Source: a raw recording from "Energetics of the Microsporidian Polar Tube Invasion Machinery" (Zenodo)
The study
The authors examine the energetics of the polar tube, the invasion apparatus of microsporidia. For this dataset they filmed live Anncaliia algerae spores in a polar tube firing (germination) assay, in media thickened with 0, 0.5, 1, 2, 3 or 4% methylcellulose; 0% is the control.

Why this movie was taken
It is one of many single-spore recordings collected to compare firing across media of different viscosity; this is spore 4 of the 1% condition. A single greyscale channel of high-speed transmitted light (exact contrast method uncertain) is shown, with no fluorescent marker: brightness reflects refraction and focus. There are 161 frames, 7.59 ms apart (about 132 per second), from 0 to 1.21 s; 0.1524 µm per pixel; field 53.5 µm wide by 65.7 µm high. Time 0 is only the clip start; the germination trigger, its timing and the temperature are not given. The authors cropped the clip in space and time around one spore, but other spores and their tubes may be in view; which spore is number 4 is not marked. Light smoothing and a fixed nonlinear contrast curve boost faint detail; objects out of focus may be faint or lost.

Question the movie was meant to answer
In 1% methylcellulose, does a spore fire its polar tube during the clip, and if so, when, how fast and how far?

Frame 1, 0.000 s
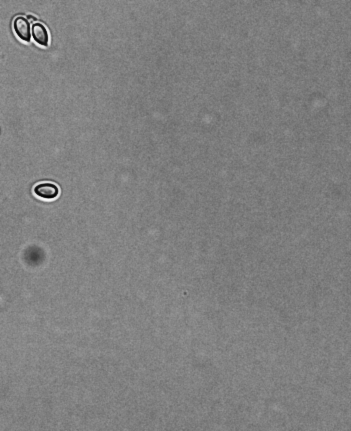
Anncaliia algerae spores are dormant, thick-walled parasite cells, each packed with a single-use invasion device. From other work, the polar tube lies coiled inside the spore, anchored to a disc at the apical end, with the infectious sporoplasm and its nuclei, a membrane stack called the polaroplast and a posterior vacuole sharing the space. A germination cue is thought to raise osmotic pressure behind the rigid chitin and protein wall (PMC10381864). The apex then gives way and the tube shoots out, probably turning inside out as it goes, reaching many times the spore's length within about a second and carrying the sporoplasm toward a host cell. The methylcellulose thickens the surrounding fluid, so the experiment asks how the spore's stored energy copes with added external drag.

No spore is visibly firing yet. One isolated spore, about 4 by 2 µm, and a touching pair keep smooth, complete, strongly refracting outlines, and no filament leaves any of them. In the pair, the apical end of each spore looks darker than the rest, so its contents are still densely packed or refract differently there. A blurred round body nearby is far from focus and may be dirt in the light path rather than a spore. The spores therefore look poised, but this frame cannot show whether any has already been triggered, and a tube out of focus could be missed.

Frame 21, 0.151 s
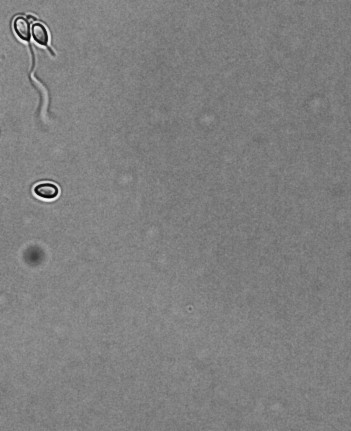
Both spores of the touching pair have germinated, each pushing a polar tube out of one narrow end, presumably the apex. The left spore fires first: its tube appears between 0.053 and 0.076 s and reaches about 13 µm, over three spore lengths, by 0.151 s. It advances at a roughly steady 150 µm/s, so 1% methylcellulose does not prevent rapid firing. The right spore follows some 50 ms later, showing a stub at 0.129 s that is now about 2 µm long. A shared germination cue could explain the near-synchrony, but two events cannot show that one spore triggered the other.

The first tube lengthens at its far end while its bend near the middle stays in place, as expected if new tube everts at the tip rather than the whole shaft sliding forward. Beyond the bend it looks wider because it leaves focus, so its length is a minimum. Neither spore wall visibly collapses, consistent with a rigid shell. The isolated spore remains unfired.

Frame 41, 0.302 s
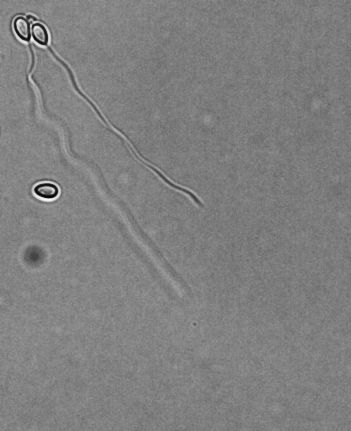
Both polar tubes are still firing, and the stored energy is driving their tips faster through the thickened fluid than at the start. The left tube grows from about 13 to at least 47 µm, averaging roughly 225 µm/s, so the earlier 150 µm/s did not hold throughout. The right tube starts slowly, near 75 µm/s, then accelerates to about 300 µm/s and reaches roughly 35 µm. Longer tubes should meet more drag if the whole shaft slides, yet neither tip stalls. Driving pressure may still be building, or early resistance near the spore may have eased; for the blurred left tube, changing tilt could also alter its apparent speed.

As the tubes lengthen, the dark contents behind each apex clear, in the right spore only after about 0.20 s, when its tube speeds up, while the isolated spore's interior does not change. Tube coils or the polaroplast are probably leaving or unpacking from the front of the spore. Successive bends stay near where they formed while new tube appears beyond them, strengthening the case for eversion at the tip. Both spore walls remain upright and unshrunken, no sporoplasm is distinguishable at either tip, and the isolated spore stays unfired.

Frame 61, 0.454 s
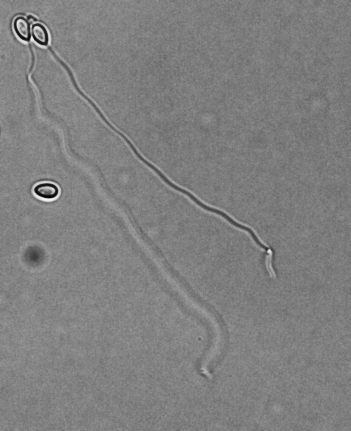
Both polar tubes are now decelerating, probably because most of the coiled tube has been used and driving pressure is falling. The right tube slows from about 230 µm/s to roughly 30 µm/s, reaching about 51 µm in length. The left tube adds about 16 µm at an average near 110 µm/s and now spans at least 63 µm, some 15 spore lengths. So the earlier acceleration was followed by a decline. Growing drag along the tube or in its lumen could also slow firing.

Each tube changes course near its end: the right forms a sharp kink that stays nearly fixed while a short segment emerges beyond it, again favouring tip eversion. The left's distal part curves and bulges as its tip comes into focus. Buckling against the viscous medium or contact with a chamber surface could explain this. The sharper bright tips may be focus effects; neither carries a clear sporoplasm droplet. Both walls keep their shape, and the isolated spore remains unfired.

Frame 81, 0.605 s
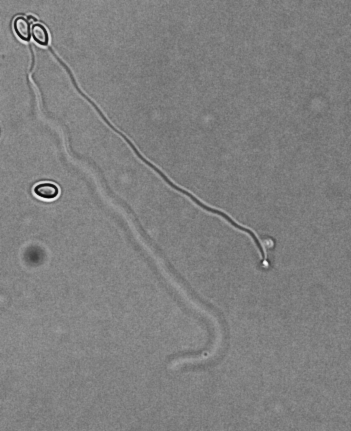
Both polar tubes have nearly spent their rapid forward extension, and their far ends are now curling and swinging through the medium. The left tube's end sweeps about 4 µm sideways in the first 20 ms, then creeps at roughly 10–20 µm/s as it builds a hook that leaves focus. The right tube's end swings from one side of the shaft to the other, passing out of focus, while its bright bend shifts about 2 µm. These ends are therefore not firmly stuck to a surface, and the right kink does not stay fixed, so it is weaker evidence for eversion. Residual tip growth, elastic recoil or torsion could drive the swing.

A rounded, refractile body about 1.5 µm across sits beside the right shaft by the end. It is the last stage of the swing: the blurred distal segment passes across the shaft and foreshortens into it, so it is most likely the tube's end seen nearly end-on rather than emerging sporoplasm. The proximal shafts and both spore walls hold their shape, and the isolated spore remains unfired.

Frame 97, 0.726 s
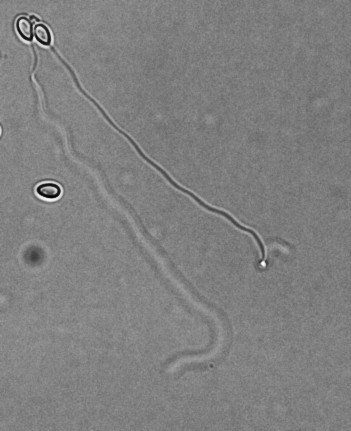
Both polar tubes are still lengthening, though more than tenfold slower than at peak firing. Beside the right shaft, the rounded tube end at 0.605 s opens over this interval into a blurred, curved segment. It lengthens away from the shaft by roughly 2.5 µm, at about 25 µm/s at first and closer to 12 µm/s by the end. The bright spot is probably a turn through the focal plane. Slow eversion at the hidden tip fits, although uncurling of tube already released would look similar.

The left tip advances about 1.2 µm relative to its spore, a steady 10 µm/s, while its large bend keeps its distance from the spore. New tube is therefore probably still being added at the end, driven by what is left of the pressure. The fired pair, the isolated spore and the out-of-focus left bend all shift by the same 0.3–0.4 µm, so the sample as a whole is moving and this is not recoil. Neither tip shows a sporoplasm droplet, both walls keep their shape, and the isolated spore remains unfired.

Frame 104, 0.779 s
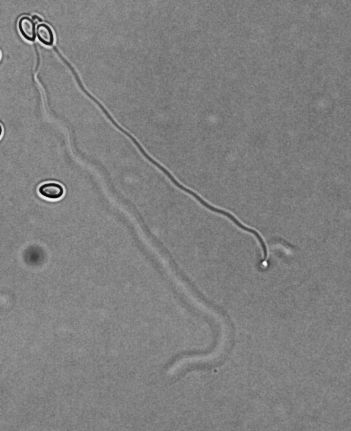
The left polar tube is still creeping out, while the right tube has nearly stopped. Measured against its own spore, the left end gains about 0.4–0.5 µm in 53 ms, close to the 10 µm/s it has kept since rapid firing ended, against peaks above 200 µm/s. The right tube's distal segment gains only about 0.2–0.3 µm, near 5 µm/s, so its slow phase is fading unless its tip continues out of focus. The tube supply is probably almost used up, or the remaining pressure barely overcomes friction and drag.

The bends, hook and focal turn persist, so the released tubes are not recoiling noticeably. The fired pair, the isolated spore and the left tube's out-of-focus bend move together by another 0.4 µm although they lie at different depths. Flow through the medium would be expected to carry them unequally, so the stage or chamber is probably moving. The blurred round body that stays put is then most likely dirt in the light path. No sporoplasm droplet is visible, and the isolated spore remains unfired.

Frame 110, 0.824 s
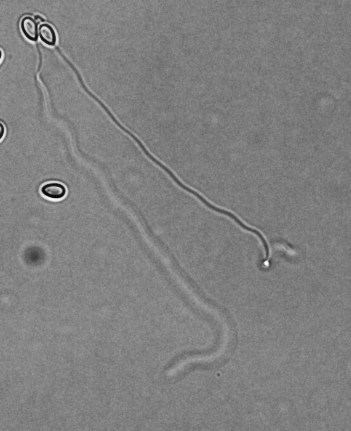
The left polar tube goes on lengthening very slowly, while the right tube shows no measurable growth. Relative to its spore, the left end gains about 0.4 µm in 45 ms, again near 10 µm/s. On the screen the tip looks almost still only because the whole sample shifts the other way by 0.3–0.4 µm over the same time. The right tube's distal segment keeps its visible length, although a tip out of focus could still be creeping.

In this species, firing has been described as elongation, then a static phase with no change in length, then emergence of the cargo (PMC10381864). The right tube fits a static phase. The left fits it only loosely, because some pressure evidently still pushes tube out. The tubes keep their bends, so they show no obvious slackening or recoil. Neither shortening nor a droplet is visible, and the isolated spore remains unfired.

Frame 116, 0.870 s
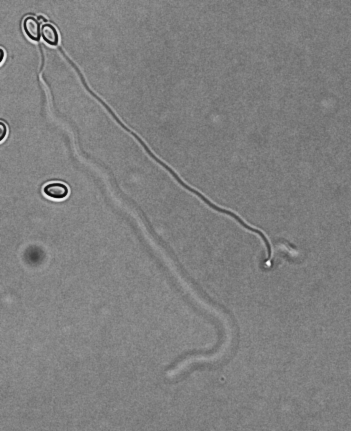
The left polar tube keeps creeping outward and the right tube stays paused, so both spores remain between extension and cargo release. The left end gains another 0.4–0.5 µm relative to its spore, still about 10 µm/s, as the sample shifts by nearly the same amount in the opposite direction. Slow eversion under residual pressure explains this steadiness better than a passive lag in flowing medium, because the left tube's bend moves exactly with the spores. The right distal segment keeps its visible length.

The right tube's proximal shaft keeps the same contrast and course as before, so nothing in it shows cargo moving. A small break in its dark line about 17 µm from the spore, clearest around 0.86 s, lies where the shaft already looked fainter, and could be a passing particle or a slight focus change. Neither tube shortens, no sporoplasm droplet is visible, both fired walls hold their shape, and the isolated spore remains unfired.

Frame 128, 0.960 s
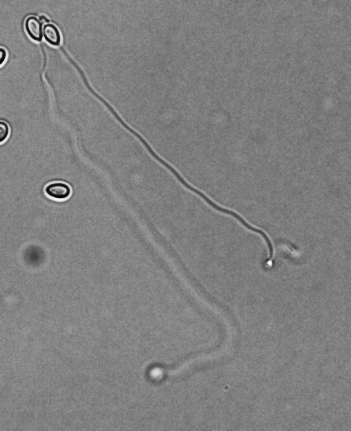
The left spore's polar tube is now delivering its cargo: a rounded body, almost certainly the sporoplasm, swells from the tip. The blurred end creeps about 1 µm further up to 0.930 s, slightly faster than before, a faint bulb forms by 0.945 s, and by 0.960 s it is a bright, dark-rimmed sphere roughly 2–3 µm across, though defocus makes its size uncertain. Release thus begins nearly 0.9 s after the tube first appeared and takes only tens of milliseconds. It follows about 0.4 s in which this tube lengthened at only some 10 µm/s. That slow phase was therefore not fully static, and cargo was probably reaching the end while residual pressure was still everting the last of the tube.

The distal tube becomes paler and its terminal waves smooth out as the sphere brightens, perhaps because cargo has left the lumen, though a change in tilt could contribute. It does not clearly shorten yet. The right tube shows no droplet and keeps its bends; both fired walls hold their shape, and the isolated spore remains unfired.

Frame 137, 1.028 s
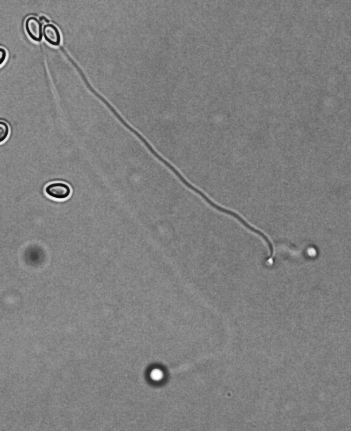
The second spore of the pair now delivers its cargo too. A faint ring forms at the far end of the right tube's distal segment by 1.006 s, and by 1.028 s a bright sphere, almost certainly sporoplasm, sits there. Release comes nearly 0.9 s after that tube first appeared, much like the left. The spores' initial stagger of about 50 ms thus persists, suggesting a similar firing programme in each.

The left sporoplasm brightens and broadens until about 0.998 s, then changes little, so its discharge is largely complete, although focus affects its apparent size. Its tube fades over most of its length, as expected if refractile cargo has left the lumen. Its proximal waves straighten while both ends stay within about 1 µm, implying modest shortening, probably by elastic recoil, unless bends moved out of plane. The right shaft remains dark and wavy, perhaps still loaded. Both fired walls hold their shape, and the isolated spore remains unfired.

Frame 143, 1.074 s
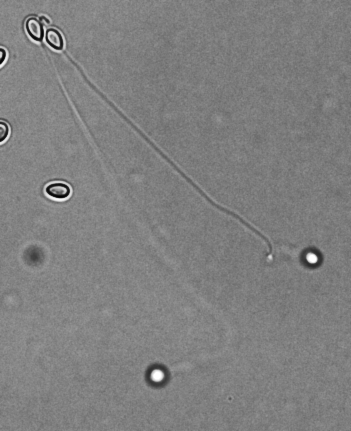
The right spore is completing its sporoplasm delivery, and its polar tube is now shortening under tension. The sphere at the tube's end grows steadily, its dark-rimmed outline widening from roughly 2 to 3.5 µm, though defocus affects its size. The shaft's waves straighten from about 1.036 s, and by 1.074 s it looks thinner and paler. This supports the earlier guess that the dark shaft was still loaded, although tilt could also alter its contrast.

After 1.059 s the right spore is tugged about 0.8 µm toward its tube, partly separating from its partner, while the isolated spore stays put, so drift cannot explain the move. The spore-to-turn distance falls by about 1 µm even as the waves disappear, showing shortening unless the tube is tilting. An emptied tube wall recoiling elastically is a plausible cause.

The left tube's proximal part straightens further and sharpens into view, and its sporoplasm barely changes, consistent with discharge being complete. Both fired walls hold their shape, and the isolated spore remains unfired.

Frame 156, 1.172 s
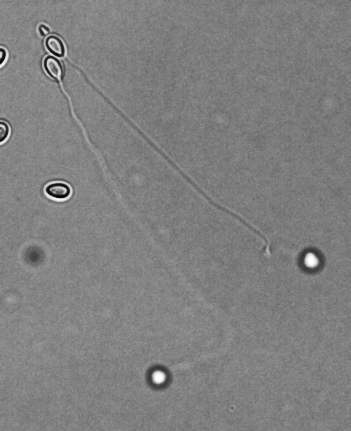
The left spore's emptied polar tube is recoiling and pulling its own spore toward the tube. The spore barely moves until 1.089 s, then jumps about 3.6 µm. A single exposure catches it at both the old and the new position, so the jump takes less than one 7.6 ms frame and exceeds 450 µm/s, faster than the tube ever extended. It slides past its partner, then slows to roughly 30–60 µm/s, moving about 6.5 µm in all. The isolated spore stays put and the left sporoplasm shifts by only about 0.4 µm, so flow cannot explain it. The tube was straight and taut beforehand and turns wavy after the jump. Tension therefore probably built up while the spore was held, perhaps by its partner, and then released suddenly. The spore-to-sporoplasm path shortens by about 6 µm, near a tenth of the tube, although tilt could contribute.

The right spore is drawn about 1 µm further as its thinning, paler tube also shortens. Its sporoplasm enlarges until roughly 1.14 s and then plateaus, so delivery is probably complete. Both fired walls hold their shape, and the isolated spore remains unfired.

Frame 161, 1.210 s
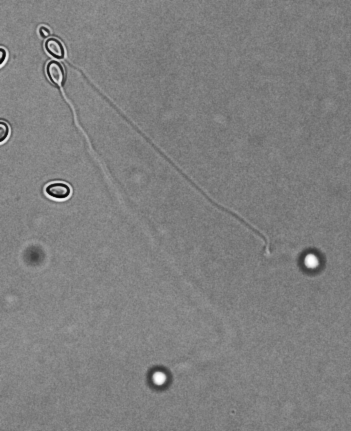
The left spore's polar tube is still recoiling, but the tension is nearly spent. It draws its spore only about 1 µm toward the tube in 38 ms (roughly 25 µm/s), against more than 450 µm/s at release. This slow decline fits an elastic tube relaxing against viscous drag. The spore slides further past its partner and swings into line with its shaft. The shaft stays wavy, so it is no longer stretched straight. The right spore and the small body beside it shift together by about 0.3 µm, through weak recoil of the right tube or dragging by the neighbour.

Both sporoplasms keep their size and barely move, which supports completed delivery. The fired spores stay full-sized. Their interiors look paler than the isolated spore's, but the dark apical contents had already cleared while the tubes were extending, so paleness alone does not date the emptying. The isolated spore never fired. In 1% methylcellulose, then, two spores fired tubes mostly within 0.4 s, to about 63 and 51 µm by 0.454 s and at least 68 and 54 µm after the slow creep, and both released sporoplasm nearly 0.9 s after their tubes appeared.

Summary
Each *Anncaliia algerae* spore stores a coiled polar tube, which internal pressure is thought to evert and use as a conduit for infectious sporoplasm. Two touching spores fire here. The left tube appears between 0.053 and 0.076 s and the right by 0.129 s. Both accelerate, slow by 0.454 s, and have then reached at least 63 and 51 µm. Dark contents behind each apex clear during this extension. New tube emerging beyond earlier bends fits tip eversion but does not prove it. The distal ends then swing. The right tube's visible end stops growing by about 0.8 s, but the left keeps creeping at about 10 µm/s until release. Sporoplasm emerges at the left tip from about 0.945 s and at the right from about 1.006 s; each swells into a sphere while its shaft becomes paler. The tubes then straighten and shorten. Recoil draws the right spore from 1.059 s and jerks the left spore forward just after 1.089 s, slowing by 1.210 s. Both walls keep their shape throughout. The isolated spore never fires. A shared shift of about 1.7 µm between 0.66 and 0.92 s is movement of the whole sample.

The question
Yes: two spores fire fully in 1% methylcellulose (0.151–0.454 s), and discharge shows by 0.960 and 1.028 s. Left: about 150 µm/s at first, then averaging 225 µm/s, to about 63 µm at 0.454 s and at least 68 µm before release. Right: about 75 µm/s rising to 300 µm/s, to about 51 µm and then at least 54 µm. Most extension takes roughly 0.4 s per tube. The movie clearly answers whether and when spores fire, but how fast and how far only partly: defocus and tilt make lengths minimum estimates and speeds approximate. Spore 4 is not marked, so these values cannot be assigned to it. A 0% control recording shows the same sequence of fast extension, slow creep and late release, but one spore cannot measure an effect of viscosity. The delay from trigger to firing is unknown.

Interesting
1. Both spores release sporoplasm nearly 0.9 s after their tubes appear, well after most extension. The delay is not a fixed interval: it is about 1.3 s in one 0% recording and 1.7 s in another 1% recording, and the whole process has been put at 1.6 s in this species (PMC10381864). The left tube still creeps during the wait, so the published static phase is not strictly static here. A slow end to eversion or a gated exit could set the delay. Labelling nuclei and tube together across many spores would show when cargo travels and waits.

2. The emptied tubes recoil strongly enough to drag spores: the left spore jumps about 3.6 µm within a single 7.6 ms frame while its sporoplasm barely moves. The tube wall probably stores elastic energy, and the partner may have held the spore back. I am confident of the pull, less so of its cause. Optical tweezers on fired tubes, and filming single spores in three dimensions, would test both.

3. Both tubes speed up before slowing, although drag should grow if the whole shaft slides. The right spore's dark apical contents begin to clear just as its tube accelerates, so easing resistance or unpacking inside the spore could explain it, as could rising pressure. I am moderately confident, more so for the sharper right tube. Fast three-dimensional tracking across viscosities and external osmolarities would separate drag from driving pressure.

